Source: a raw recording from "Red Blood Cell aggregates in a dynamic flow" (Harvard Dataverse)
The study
The authors develop an automatic method to detect red blood cell aggregates in microchannel flow. Human cells in their own plasma are sheared by a second, co-flowing stream. The collection covers two samples, three hematocrits (5, 10, 15%) and five flow rates (5 to 35 µL/hr), one recording each; sample and temperature are confounded.

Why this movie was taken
It is the sample #11 condition at 15% hematocrit, 10 µL/hr, 37 °C, listed shear rate 11.5/s. Transmitted light, 20X, cropped to the blood layer (entraining fluid above, wall below; inferred). Only the processed video exists. Tint is neither a stain nor an identity: it codes detected size in each frame, indigo/blue (smallest) through cyan, green, yellow and orange to red (largest); order inferred, limits unknown. Small black circles appear to mark centroids. Touching or overlapping cells may be tinted as one object, so a colour change need not mean binding or break-up. Flow is right to left (inferred). Motionless specks are probably dirt. 60 frames, 0.125 s apart as listed, subsampled from 160 frames/s; about 0.54 µm/pixel (inferred). Time since flow onset is unknown; no stimulus is recorded.

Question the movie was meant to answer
What sizes of red cell objects are detected under this flow condition, and how do they move and change, if at all?

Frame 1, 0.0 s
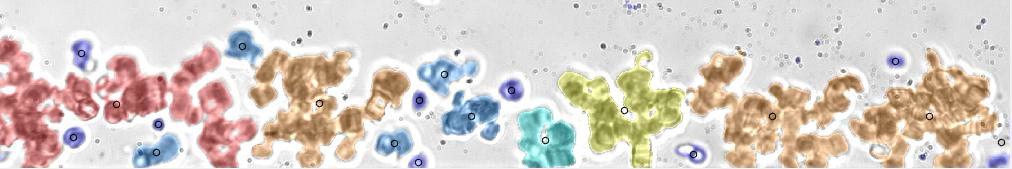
Human red cells are travelling here in their own plasma, beside the channel wall, while a co-flowing stream drags the layer along and shears it. At rest or low shear, plasma proteins, chiefly fibrinogen, draw the discs face to face into rouleaux, which branch into larger clumps. This attraction is weak and reversible: it acts either by proteins bridging neighbouring membranes or by depletion, in which excluded proteins push cells together. Flow works both ways, bringing cells into collision and pulling contacts apart. The recording asks what balance holds at 15% hematocrit and a listed 11.5/s, a rate at which normal blood is usually still partly aggregated.

At this moment the layer is strongly clustered. Most cells sit in irregular, branched groups many cells across, separated by plasma gaps, with only a few single discs and small groups between them. The detector places the clumps in its larger size classes, but the largest object is joined partly by narrow necks, and the close-up shows overlapping outlines there, so it may be several aggregates merely touching or stacked in projection. The fluid beyond the layer is nearly free of red cells, so little mixing is evident. One frame cannot show whether these clusters are growing, stable or breaking.

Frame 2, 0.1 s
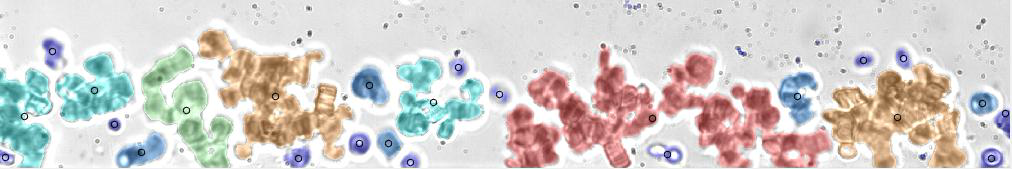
The clumps ride downstream largely as coherent bodies, which suggests that face-to-face contacts inside them withstand the flow for at least this eighth of a second. Matched by shape, most of the layer shifts about 15 to 19 µm, while the 20 µm nearest the wall advances only about 9, so shear is already plain. At the listed timing this gradient is only about 1/s, far below the listed 11.5/s: the flow may have been slower here than listed, or the scale or timing may differ.

The boundaries between clumps change more than their cores. The former largest downstream object is now detected as three, parted at its narrow necks, which supports the earlier suspicion of loosely joined neighbours. Mid-layer, clumps previously separate are now counted as one large object, while a small side arm of one is counted separately. Fast and slow parts of the layer are probably pressing some neighbours together and drawing others apart. These pairings could also be overlap or thresholding, so neither net growth nor true bond rupture is established.

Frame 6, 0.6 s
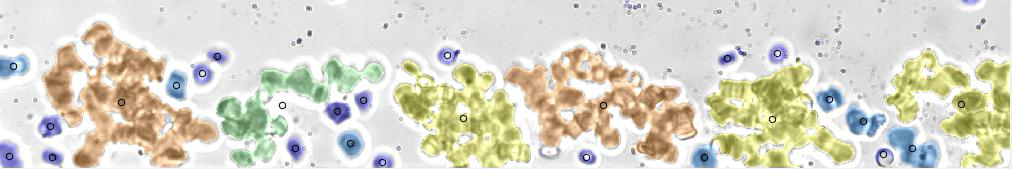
Shear is now visible as a driver of collisions. A single cell beside the wall advances only about 4 µm per step, whereas isolated cells along the outer edge cover roughly 12 to 21 µm, strengthening the earlier hint of wall lag.

The downstream pair shows the likely consequence: the trailing clump closes on the slower one ahead, the plasma gap between them narrows, and they then travel as one more compact body for the last three frames, taking in a short stack of cells nearer the wall. This lasting union probably lets new membrane contacts form, though stacking in projection could look similar.

Other joins are fleeting. A slender bridge links this body to a looser group behind it, then is gone a step later. Farther upstream, a compact clump alternates between counted alone and joined to its neighbour, and the large object finally reads as three. Those size jumps are marginal contacts or detection flicker, not proven break-up; the clump cores hold.

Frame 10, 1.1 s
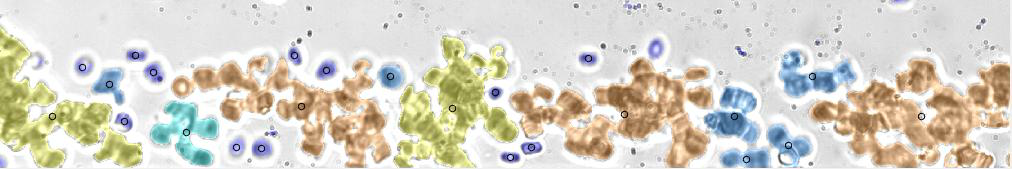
The layer is exchanging neighbours more than clearly gaining or losing aggregation. The looser group's outer chain parts from its wall-side portion, and the faster clump behind catches it; they count as one for the last two frames. Farther upstream, one clump divides at its neck: its leading lobe pulls ahead while the trailing lobe ends grouped with the clump behind. Shear probably opens thin necks of few contacts, while the many-contact cores persist. Short stacks still show edge-on discs, consistent with rouleaux. Brief joining of whole clumps into the largest size class is probably touching or overlap.

The earlier downstream union holds in its core as it leaves. It first takes in wall-side cells of the looser group for two frames, then loses part of them at 1.0 s, so its size class rises and falls through exchange at its tail as well as exit from view.

The wall-side band as a whole advances roughly half as far as the outer layer, but single cells near the wall range from about 4 to 14 µm per step. They may lie at different depths, or be carried along by neighbouring clumps.

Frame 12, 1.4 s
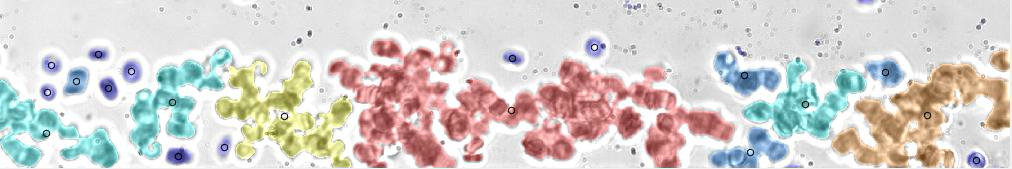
Flow is redistributing peripheral cells between clumps. The union counted at 1.1 s does not hold: the looser group's outer chain comes away from the clump that had caught it. The chain's leading cells detach and end as two singles, while the rest is counted with the slow four-lobed clump ahead. Such chains are held by few contacts and probably yield first.

Upstream, a clump's leading lobe is counted first with the clump in front; one step later its core and a trailing short stack join too, giving a single largest-class object. Its narrow necks and plasma gaps suggest a train of clumps in contact, not one new aggregate. The large object behind it meanwhile parts into separate bodies with plasma between them.

A velocity difference persists: an outer single covers about 20 µm per step, a wall-side one about 3 µm. A second wall-side cell is apparently overrun by the advancing clump, so capture is plausible, but adhesion is unproven.

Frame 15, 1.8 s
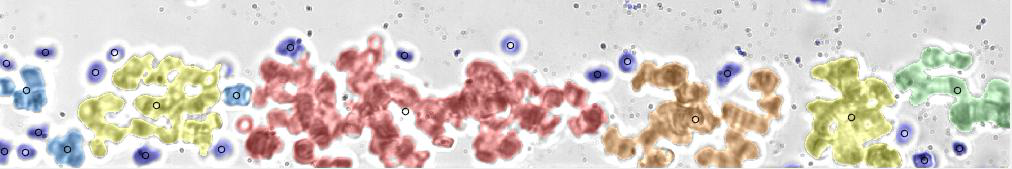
Shear is now sorting strong junctions from weak ones. The two mid-layer clumps that met at 1.4 s stay joined for the next three steps, their cores keeping pace at about 13 µm per step. That durability makes some membrane bonding more plausible than I allowed, though stacking remains possible. Thinner links fail: another clump joins this train's tail at a narrow neck, then is separate a step later.

Downstream, the object made of the outer chain and the slow four-lobed clump breaks into three pieces with plasma between them. The clump that had earlier caught the chain is briefly counted with the train behind, then is separate again, leaving some rear cells behind. It overtakes the slower fragments and is counted with them as one open group, so break-up supplies material for re-collection. This union is only one frame old.

Upstream, a large clump divides and its plasma gap persists for two frames, suggesting real separation. Two wall-side cells counted with its front part are then counted alone behind it, so contact with a passing clump need not mean capture.

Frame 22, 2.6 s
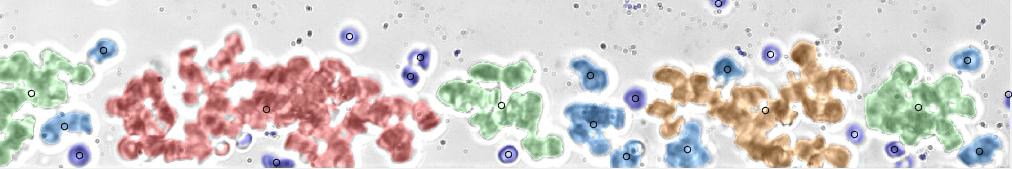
The mid-layer train is being folded into a denser body while the whole flow slackens. Its trailing clump moves faster than the part ahead, so the train shortens and the neck between its cores disappears, probably adding membrane contacts, although stacking could contribute. Its front is less secure: the leading part stands apart behind plasma for one frame at 2.1 s, with a single cell in the gap, then is counted with the body again from 2.3 s. A piece of its tail chain splits off at 2.0 s; some of its cells seem to be recollected from 2.4 s.

Ahead of the train, the open group formed at 1.8 s sheds its leading piece by 2.0 s, but the rest leaves view as one body. Behind the train, another open group divides, rejoins and divides again. A short rouleau within it keeps its edge-on discs stacked while its links to neighbours come and go, which supports face-to-face contacts outlasting side links. Farther upstream, one clump's outer arm transfers to the clump ahead and stays with it from 2.3 s.

The slackening is layer-wide: an outer single slows from about 14 to 11 µm per step, a wall-side one from 6 to 4, and the layer as a whole by roughly a quarter. Weaker shear could favour contact, but nothing here shows what slowed the flow.

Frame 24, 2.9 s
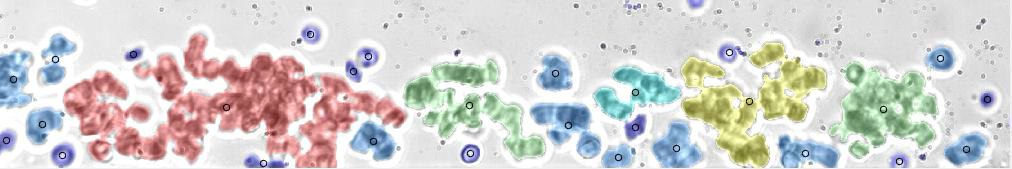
Short stacks are flexing under shear while clumps trade weakly held arms. Near the wall at the downstream end, a curved rouleau bends from an open arch into a compact C, its span falling from about 28 to 20 µm without dividing. Its discs probably tilt or slide across deformable contacts, although turning in depth could also shorten it.

The mid-layer train stays one body but stops compacting: its front edge outruns its tail and plasma gaps at the front widen. A tail group separates and stays apart for two frames. Upstream, one clump loses a wall-side group, then its leading arm parts from its core. That arm has taken in a single cell ahead, while a cell at its inner end comes away.

Outer cells with plasma visible between them are sometimes counted together, which weakens my reading of brief unions as contact. An outer single holds near 10 µm per step, so the slackening has not clearly continued.

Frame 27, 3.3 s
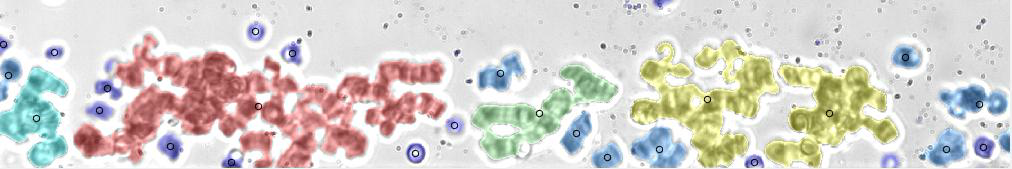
The large body is being rebuilt from both ends: shear strips its front while a faster clump feeds its tail. Its leading group detaches by 3.0 s, leaving a single cell in the gap, and stays apart until it is leaving view, so the widening front gaps seen earlier probably marked a failing neck. At the tail, the clump behind closes in and is counted with the body from 3.1 s. Its largest-class status therefore reflects exchange, not simple growth, and contact at this new tail junction is still uncertain.

The arriving clump first loses the wall-side end of its trailing arm to a short rouleau behind, which keeps it. Its own outer rouleau stays straight at about 36 µm, supporting strong face-to-face contacts beside weaker side links.

Upstream, two clumps nearly close their plasma gap, and a faster outer cell reaches one's arm, a possible capture. A wall-side single matches outer cells at about 10 µm per step while another covers only 2, so depth probably matters. The slackening has resumed: the outer layer now advances about 9 µm per step, against about 15 in the first second, so these exchanges proceed under weaker shear.

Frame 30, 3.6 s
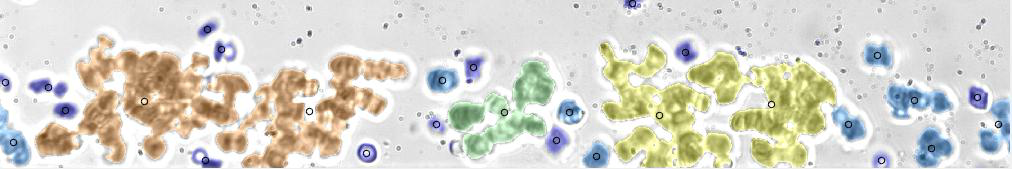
The large body is reworked by shear inside while its newest junction proves weak. Its outer core moves about 9 µm per step against 5 to 7 for the front arm, so the core closes on the arm and much of the plasma cleft between the outer and wall-side parts disappears. This folding probably adds contacts, though overlap could look similar. The clump counted at its tail since 3.1 s is separate again at 3.6 s, so firm bonding there now looks unlikely.

Behind it, a looped rouleau opens at its leading end and stays open for two frames. The next two clumps, briefly counted as one, part, and by 3.6 s an outer lobe of the front one is counted with the rear one. An outer arm breaks: one cell rejoins the front clump while its neighbour stays single.

Beyond the large body, a free disc turns from face-on to nearly edge-on within 0.3 s, consistent with tumbling in shear.

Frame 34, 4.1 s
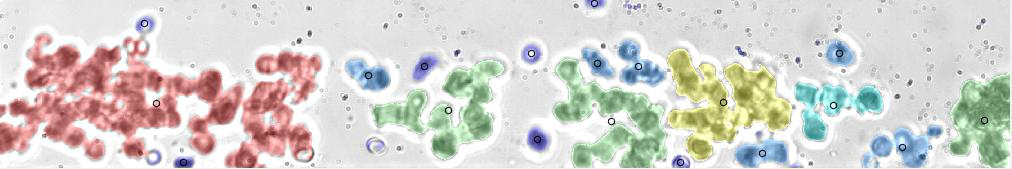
Shear is taking the ends off aggregates while faster neighbours collect the pieces. The straight outer rouleau of the clump trailing the large body thins beyond its thick leading stack and parts there at 3.8 s. A step later its terminal disc is alone as well. The middle piece is counted with the clump again from 4.0 s, but the terminal disc, at about 6 µm per step against about 9 for the rest, is caught by the small group behind and kept for two frames. I therefore overrated face-to-face contacts at 3.3 s: rouleaux can open along their length, although one of these gaps closed again.

Capture depends on relative speed. A disc moving about 12 µm per step reaches the looped rouleau and stays with it for three frames, while a wall-side neighbour at about 2.5 is left behind. Upstream, a short stack gains a fast cell at its tail, then a slow one at its front. The clumps ahead shed a single cell and a curved outer piece, both still separate at 4.1 s.

The large body's cleft keeps closing, leaving only small plasma pores, so its folding continues. The trailing clump's leading lobe now reaches it; this largest-class union is one frame old, and the earlier one failed.

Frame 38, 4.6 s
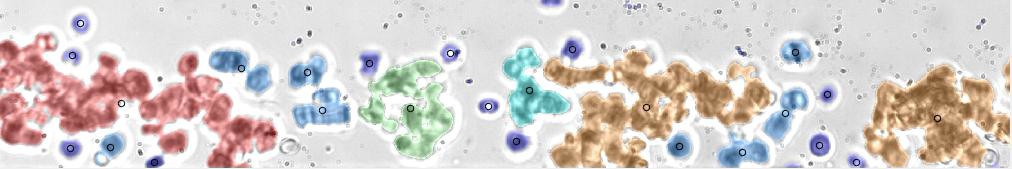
The flow is pulling rouleaux apart at their links while older junctions get a second chance. In the looped aggregate, the short leading rouleau advances about 10.6 µm per step against 8 for the rest. The cells joining them stretch into a thin tether by 4.3 s, and the pieces are separate from 4.4 s. The rouleau's edge-on discs stay stacked, so the side link, with few contacts, probably failed first.

The trailing clump's union with the large body now lasts all five frames, so at 3.6 s I dismissed bonding there too readily. That clump still loses its outer rear cells, which lag at about 7.5 µm per step against 10 for a cell that stays attached.

Mid-layer, two clumps remain counted together from 4.3 s as the front one sheds its leading lobe. Upstream, the entering clump overtakes a wall-side group, a possible capture, while a plasma cleft opens behind its own core. Its rising size class partly reflects entry into view.

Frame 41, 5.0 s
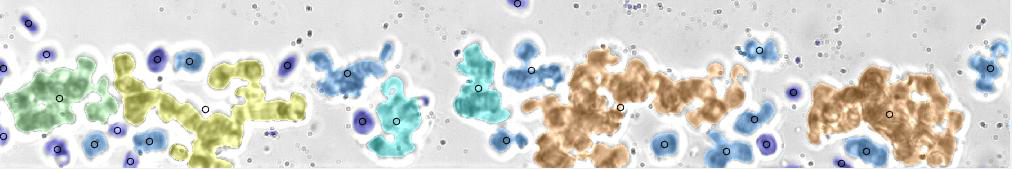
Shear is now splitting aggregates between faster outer and slower wall-side parts. In the looped aggregate, the outer arm advances about 10 µm per step against about 6 for its wall-side core; the pieces separate at 4.9 s and stay apart. The arm is then counted with one outer cell at each end, a possible gain.

Re-collection continues ahead. The short rouleau released at 4.4 s is counted with a cell behind it, then a small outer group, and at 5.0 s reaches the slower clump ahead, a contact one frame old. That clump has meanwhile parted from the large body, so the lasting union noted at 4.6 s was still weak.

Mid-layer, a straight outer rouleau leaves its core intact, again suggesting failure at the junction. A slow wall-side cell joins a passing clump, then is left behind. Upstream, the wall-side group also drops away as the core overtakes it, weakening the capture I suggested at 4.6 s.

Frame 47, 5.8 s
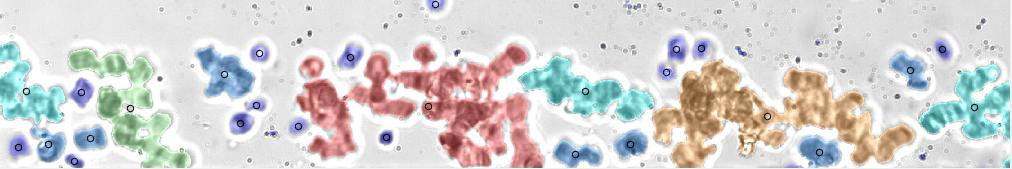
Velocity differences are stretching one aggregate while assembling another. Upstream, the dense clump unfolds from about 84 to 120 µm by 5.5 s: its front advances about 13 µm per step, its wall-side tail only 4 to 5. By 5.8 s a thin neck, probably with few contacts, links core and tail. Its front runs into a slower wall-side group, counted with it for the last two frames, while another group counted with it from 5.1 s is separate again.

Mid-layer, a faster clump (about 10 µm per step) catches a slower one (about 6) at 5.4 s and stays with it. The larger clump behind joins at 5.6 s, giving a largest-class object, but has already shed its trailing arm, which stays behind plasma from 5.5 s. Again, this is exchange more than growth.

Downstream, the slower clump briefly rejoins the large body, then breaks along its thin chain at 5.4 s. The rear piece apparently gains an outer single.

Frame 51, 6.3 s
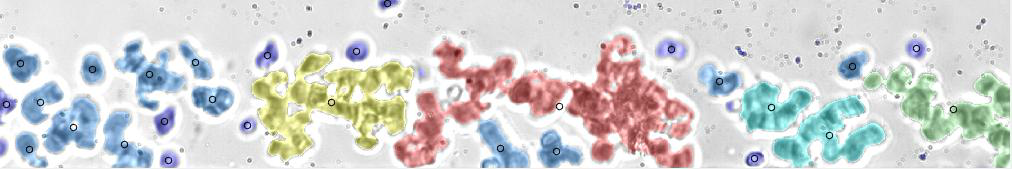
Shear now breaks the stretched aggregate at the weak point seen at 5.8 s. The thin neck fails by 5.9 s, and plasma separates the pieces from then on while the core stays dense. The tail itself is counted as two at 6.3 s, after only one frame.

The freed core overruns slower cells ahead. The trailing piece of the next clump first returns to the large body at 6.0 s and is free again at 6.1 s; at 6.3 s the core is counted with that piece and a rear part of the large body. That large body therefore drops in size class by losing its rear arms, so the new largest object is again reshuffling, one frame old and with contact still unproven. Of two outer singles the core reaches, one (about 4 µm per step) is left behind; the other stayed counted for three frames but, at about 8 against the core's 13, may only be sliding past.

Downstream, a clump disintegrates: its outer rouleau leaves intact at 5.9 s, an outer piece follows, then its wall-side tail separates, all staying apart. Break-up outpaces re-collection there.

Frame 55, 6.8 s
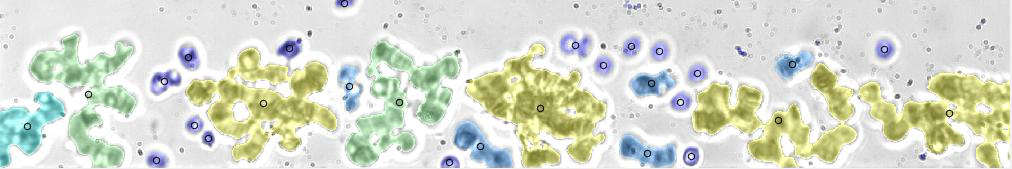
The dense core gains a compact front while losing thin links at both ends. It advances about 11 µm per step against about 7 for the lobe it caught, so the cleft between them closes and the two form one dense body by 6.6 s, probably with more membrane contacts, or partly stacked. The lobe's link to the clump ahead then fails, and the core's wall-side tail, at only 4 to 5, drops off; both gaps persist for two frames. The largest-class object was thus a passing train. The outer single I suspected of sliding past is counted apart from 6.4 s, supporting that reading, and a loose outer pair behind it separates.

I generalised break-up downstream too soon: three outer pieces regroup from 6.5 s, and at 6.8 s are counted with the slower wall-side rouleau they overrun. Upstream, two clumps stay joined from 6.5 s and, at 6.8 s, are counted with the entering clump's leading arm, a one-frame transfer.

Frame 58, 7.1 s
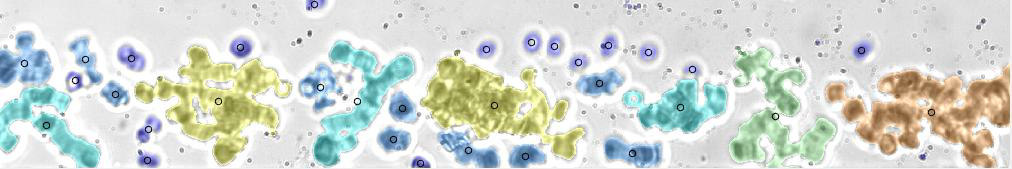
Shear is stripping clumps at their edges while lateral velocity differences separate their lobes. The dense core does not move as a rigid body: its outer bulk keeps advancing about 12 µm per step, while its front tip and rear finger cover only about 7 to 9, so outer cells slide or roll forward over the slower front. It overruns a wall-side group and is counted with it for two frames, but they separate by 7.1 s, so this was probably sliding contact or overlap. The core also loses an outer tip cell and a wall-side piece, which lags at 2.5. Both stay apart.

Upstream, the two-clump union I noted at 6.8 s fails at once: its leading lobe advances about 10 µm per step against 4 for the wall-side part, and the plasma gap widens. An outer arm leaves that part carrying a short stack, then is counted with it again at 7.1 s.

Just ahead of the core, loose leading cells pass to a small outer group for two frames, while their former clump's outer arm sheds its end by 7.1 s. Downstream, the regrouped outer lobe parts from the wall-side rouleau, but a middle arm stays with it, so re-collection there was only partial.

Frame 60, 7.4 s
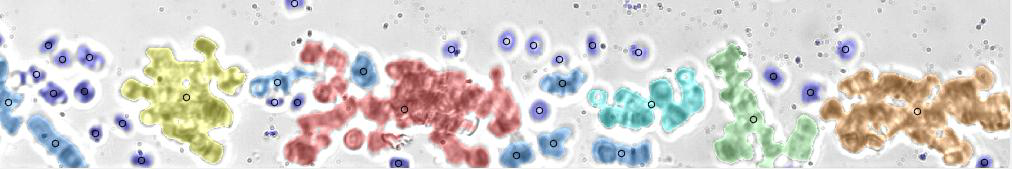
The dense core makes a new largest-class object by running into slower material, while its own trailing cells fall away. Its outer front advances roughly 14 µm per step against 7 to 9 for the clump ahead. By 7.3 s a single cell between them helps form a narrow bridge, which persists at 7.4 s. The core's rear finger covers only 8 to 9, so the core stretches. A tail cell and a wall-side tail piece separate and stay apart. Slow wall-side cells (about 2 µm per step) are again counted with the core, but one group is already separate, favouring sliding contact or overlap. The clump ahead loses an outer lobe at 7.4 s.

Farther downstream, the next clump keeps an outer single for two frames, and its plasma pores close, probably by folding. Its leading tip cell apparently detaches, so only part of its shortening is compaction. Upstream, a leading cell leaves the large clump and stays free for two frames, again showing end cells to be vulnerable.

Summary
Red cells in plasma stick reversibly, through protein bridging or depletion, while shear both brings them together and pulls them apart. Throughout this movie, branched clumps many cells across coexist with rouleaux, short stacks and single cells. The wall-side band advances about half as far as the outer layer, and single cells differ more (about 20 against 3 µm per step at 1.4 s), so clumps catch, stretch and divide. Dense cores usually travel intact, while narrow necks, side arms and end cells fail.

The flow itself is not steady. At the listed timing, the layer's mean speed falls from about 107 µm/s in the first second to about 60 by 3.3 s, then stays near 55 to 60, and the velocity gradient falls from about 1 to 0.5/s.

From 1.4 to 2.6 s, two clumps joined and folded into one compact body, its front parting only briefly at 2.1 s; its core closed on its own front arm from 3.6 to 4.1 s. Upstream, another clump stretched until its neck broke by 5.9 s. Its core then closed on a captured lobe by 6.8 s and kept shedding cells at 7.4 s. Other unions failed, including a lasting one at 4.6 s that had parted by 5.0 s. Detected objects became smaller and more numerous, but incoming blood could cause this, so dispersal is not demonstrated.

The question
The movie answers partly. Detected objects range from single cells of about 70 µm² to trains exceeding 100 µm in length and 8,000 µm² (1.6 s). The area-weighted mean falls from about 3,600 µm² in the first 2.4 s to about 1,950 in the last second, while the object count rises from about 23 to 31 and the covered area falls by about a tenth. They move downstream mostly at 4 to 16 µm per step, faster at first, with slower cells near the wall. They change by exchange: joining at 1.4 and 5.6 s, splitting by 5.9 s, folding at 2.6 s. The largest class is often a train of touching clumps, as at 1.4 s. Projection, the detector's merging of neighbours and entry or exit at the view's edges prevent a reliable size distribution or bond count. The gradient seen here is about a tenth of the listed 11.5/s, so flow, scale or timing is uncertain. One recording cannot isolate effects of shear rate or hematocrit; the single 5 and 20 µL/hr recordings at 15% hematocrit both show larger objects on average than this one, with no simple order by listed shear.

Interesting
First, junctions seem to differ in strength: rouleaux left intact at 4.4 and 5.9 s as side links failed, although one rouleau opened along its length at 3.8 s and lost its end disc. Contact area need not be the rule: in plasma, pulled cell pairs have been reported to hold harder as their contact shrinks, perhaps because mobile bridges concentrate there [PMC9763627]. I am moderately confident that junctions differ, less so why; two-cell pulling with optical tweezers, comparing face and side contacts, would test it.

Second, shear can apparently compact clumps, closing plasma clefts (2.6, 3.6 to 4.1 and 6.8 s). Folding may add contacts and protect cores. Spontaneous spreading of contact between two cells in plasma is slow, about 0.3 µm/s [PMC9763627], so the flow would have to press the cells together. Confidence is low to moderate because stacking could look similar; fast three-dimensional imaging, then a shear step to measure break-up, would test it.

Third, detected sizes fell as the flow slowed, the reverse of what weaker shear alone should do; at 15% hematocrit, larger aggregates have been measured at lower shear [PMC6053157]. Smallest-class objects stay near a dozen until about 6.2 s and reach about two dozen only at 7.4 s. The layer travels about 520 µm during the movie, nearly one field, so different incoming blood is the likelier cause and shedding a possible contributor. Confidence in shedding is low; following the same clumps with a moving stage, over replicates, would test it.

